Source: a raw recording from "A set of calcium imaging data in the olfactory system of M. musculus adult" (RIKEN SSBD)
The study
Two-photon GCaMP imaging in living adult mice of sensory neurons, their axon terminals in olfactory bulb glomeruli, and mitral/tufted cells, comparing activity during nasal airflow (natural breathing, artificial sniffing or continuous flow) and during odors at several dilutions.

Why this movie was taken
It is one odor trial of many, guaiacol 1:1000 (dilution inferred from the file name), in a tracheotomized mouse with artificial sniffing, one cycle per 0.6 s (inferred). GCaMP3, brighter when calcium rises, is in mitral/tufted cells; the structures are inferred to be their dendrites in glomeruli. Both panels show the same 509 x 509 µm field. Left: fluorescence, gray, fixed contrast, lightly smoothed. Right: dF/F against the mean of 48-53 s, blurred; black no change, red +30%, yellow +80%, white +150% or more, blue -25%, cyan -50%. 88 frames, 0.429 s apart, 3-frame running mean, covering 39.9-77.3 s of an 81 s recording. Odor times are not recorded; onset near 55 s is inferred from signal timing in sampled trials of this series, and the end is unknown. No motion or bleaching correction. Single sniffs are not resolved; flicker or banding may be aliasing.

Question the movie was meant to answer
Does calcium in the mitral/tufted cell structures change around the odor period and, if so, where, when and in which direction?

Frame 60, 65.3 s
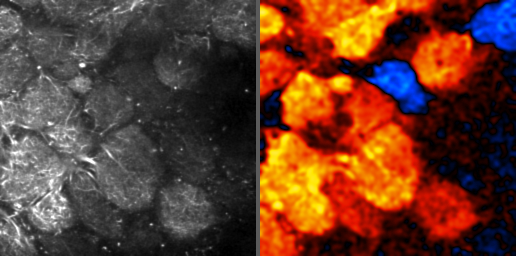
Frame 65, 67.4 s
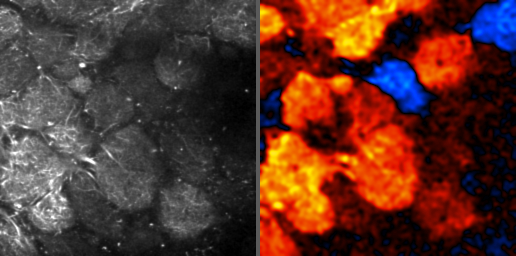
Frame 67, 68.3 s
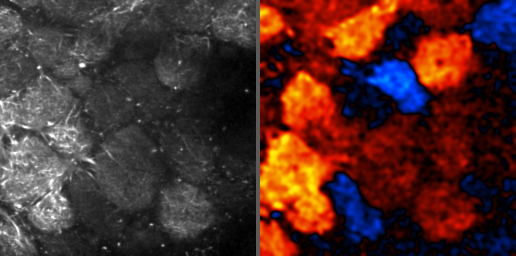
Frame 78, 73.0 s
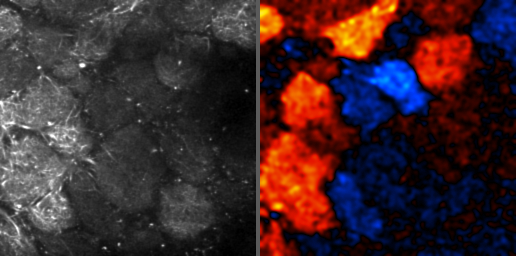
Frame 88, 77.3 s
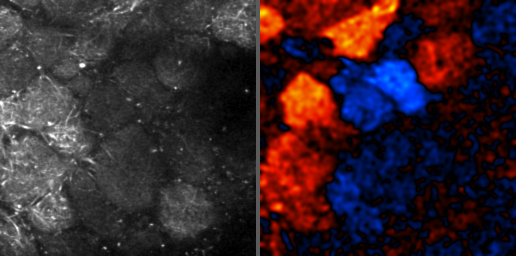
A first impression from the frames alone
An OFF rebound: the branched glomerulus goes quiet during the odor and is re-excited when its neighbours switch off. Seen: tufts here rise moderately at 55.8-58 s and fall to near baseline by about 60-67 s while the glomeruli on both sides stay excited. Between 67.4 and 68.3 s they brighten again within their own outline, stay raised until about 73 s and fade by about 74-75 s. The raw fluorescence also looks brighter. This opposes the simultaneous drop in the large central, small and dim glomeruli, and the notes do not mention it. Scatter from neighbours is a poor explanation, because the large central neighbour is losing signal and the other two hardly change. Lasting about 5 s, it is also too long for one aliased sniff. Inference: odor-driven excitation here is cancelled during the odor by inhibition that lifts faster at offset, or the tufts show post-inhibitory rebound. A 'no response' at 60-67 s would then be a balance of opposing inputs. The small dip of the same glomerulus at 54.9 s fits early inhibition, but a similar dip at 47.2 s weakens that link.

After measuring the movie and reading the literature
A smell-damped glomerulus rebounds when the smell ends
In three of three trials in one field of a mouse's olfactory bulb, a bright cluster of output-cell branches that had sunk to about its resting level during a smell brightened again when its neighbours switched off, and its sniff-linked rhythm stayed far out of step with its earlier timing; the cause was not tested.

No blank-air trial, valve trace, odor sensor or inhibition signal exists here, so cause is untested; all trials share one field and odor.

Mitral and tufted cells gather in glomeruli, which odor can excite or restrain. The first reader saw a resting-bright glomerulus excited at onset, sinking while its neighbours stayed active, then brightening as they switched off. That is seen in 3 of 3 trials. It peaks near +70%, sinks to +10, 0 and -4%, then steps up by 8, 15 and 15 points, about three to four times the largest pre-odor step. An ROI chosen only by rest brightness agrees; dim pixels in its box barely change. The surround falls, shift is at most 0.15 px and small spots do not brighten. The rise coincides with the central glomerulus's fall within the sampling. Frame averaging and excerpting could blur this, not create it.

Three corrections follow. It is not unique: three other glomeruli also step up. It is not quiet: its sniff rhythm, a 0.66 Hz alias, keeps 81-104% of its resting amplitude in odor; in the upper-right glomerulus amplitude falls by more than half and recovers. And offset does not restore rest: against the lower-right glomerulus, phase moves from about +105 degrees to -6 to -33 in odor and -42 to -72 after it, unchanged by subtracting the surround. Outside the reference, all tiles with clear rhythm at rest and after odor shifted by at least 120 degrees (11/11, 10/10, 7/7), but 17/33, 13/32 and 21/36 rest-rhythmic tiles had no clear rhythm afterwards. Aliasing leaves only the size of the shift reliable.

I favour, at about 50%, release of odor-recruited inhibition over a drive that outlasts the odor: one neighbour stays above +60% and another suppressed by 35-47% at 69-70 s. Against it, in the main movie the glomerulus never fell below rest by raw trace, and phase shifts further after offset. Intrinsic rebound is less likely but possible, since an average cannot show whether single tufts were silenced. Resumed airflow drive fits the upper-right glomerulus in level, not in phase. A non-monotonic response to residual odor (compare PMC11908152) is not separable.

OFF responses in mitral/tufted glomeruli are known: PMC8474650 found ON plus OFF in 28 of 500 measurements. The event is a repeated case of a known kind; what remains as possibly new is the lasting phase shift. The likely source paper (Iwata et al. 2017) could not be read and may show it. Fast line scans with a valve trace, blank air, an odor sensor and local GABA block would decide.

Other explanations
1. Residual-odor effect in a non-monotonic glomerulus, about 20%: lower lingering concentration excites more than the full dose. For: onset transient, phase nearer odor than rest, neighbours still active. Against: nothing measured; no concentration series. Not separable from the favoured account here.
2. Resumption of resting airflow-driven activity, about 14%. For: upper-right glomerulus returns near or below rest in level (-0.12/+0.03/+0.09) and its sniff amplitude falls from 2.7-3.0 to 1.0-1.3 then recovers to 2.2-2.7; overshoot of the others is only 8-18% and decays. Against: phase about 145-180 deg from rest.
3. Intrinsic post-inhibitory rebound, about 12%. For: overshoot at release. Against: lasts 5-8 s; sniff-following during the low phase, although single tufts may still be silenced within the average.
4. Motion, axial shift, scatter, saturation or aliasing, about 4%. Against: surround falls, shift at most 0.15 px, small spots do not rise, steps last several alias periods, 3/3. Axial shift is not fully excluded.

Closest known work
Nearest: PMC8474650 (opened): two-photon mitral/tufted glomeruli; 28/500 measurements had ON and OFF responses, 2/500 OFF, 2/500 OFF then suppression, types not seen in input. Same: ON then OFF in M/T glomeruli. Left as new: coincidence with neighbours' collapse, and a preserved but shifted sniff phase after offset; neither is in the passages read.
PMC4219419 (opened): mitral cells occasionally show off-responses, citing Davison and Katz 2007 and Kato et al. 2012. Somata.
PMC3578271 (opened): juxtaglomerular OFF calcium responses that follow stimulus duration. Different cells.
PMC8127944 (opened): cites inhibition-induced rebound in tufted cells.
PMC11908152 (opened): non-monotonic M/T glomeruli from inhibition; bears on rival 1; offset not treated in passages read.
PMC8059884 (opened): some glutamate signals onto M/T dendrites return slowly after offset.
PMC3610170 (opened): offset responses in awake mice can come from sniff bursts; not expected with inferred artificial sniffing.
PMC13116878 (opened): basal glomerular activity partly airflow-driven.
PMC5719977, PMC3243692 (opened): no OFF rise in passages read.

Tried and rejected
Scatter (ring falls; subtraction enlarges step). Lateral shift/focus (at most 0.15 px; small spots do not rise; axial shift not fully excluded). Saturation (8-10% only at onset peak, which would hide rather than create a later rise). ROI chosen by the effect (rest-brightness ROI agrees). Ring contamination of the phase (unchanged after subtraction). Simple return to resting rhythm (phase differs). The 54.9 s dip as early inhibition (ripple). Central glomerulus as phase reference (no rhythm at rest); lower-right used, its phase against a fixed 0.661 Hz clock drifting about 10 to 30 deg.
Processing: the 3-frame mean blurs the step by about 1 s and weakens a 0.66 Hz rhythm, but cannot create a multi-second step, opposite signs in adjacent areas, or a change of phase between regions. Aliasing hides waveform and reverses the sign of phase. Fixed contrast clips only peaks. The baseline window cannot create a step in raw brightness. The excerpt ends at 77.3 s, so full recovery was not seen.

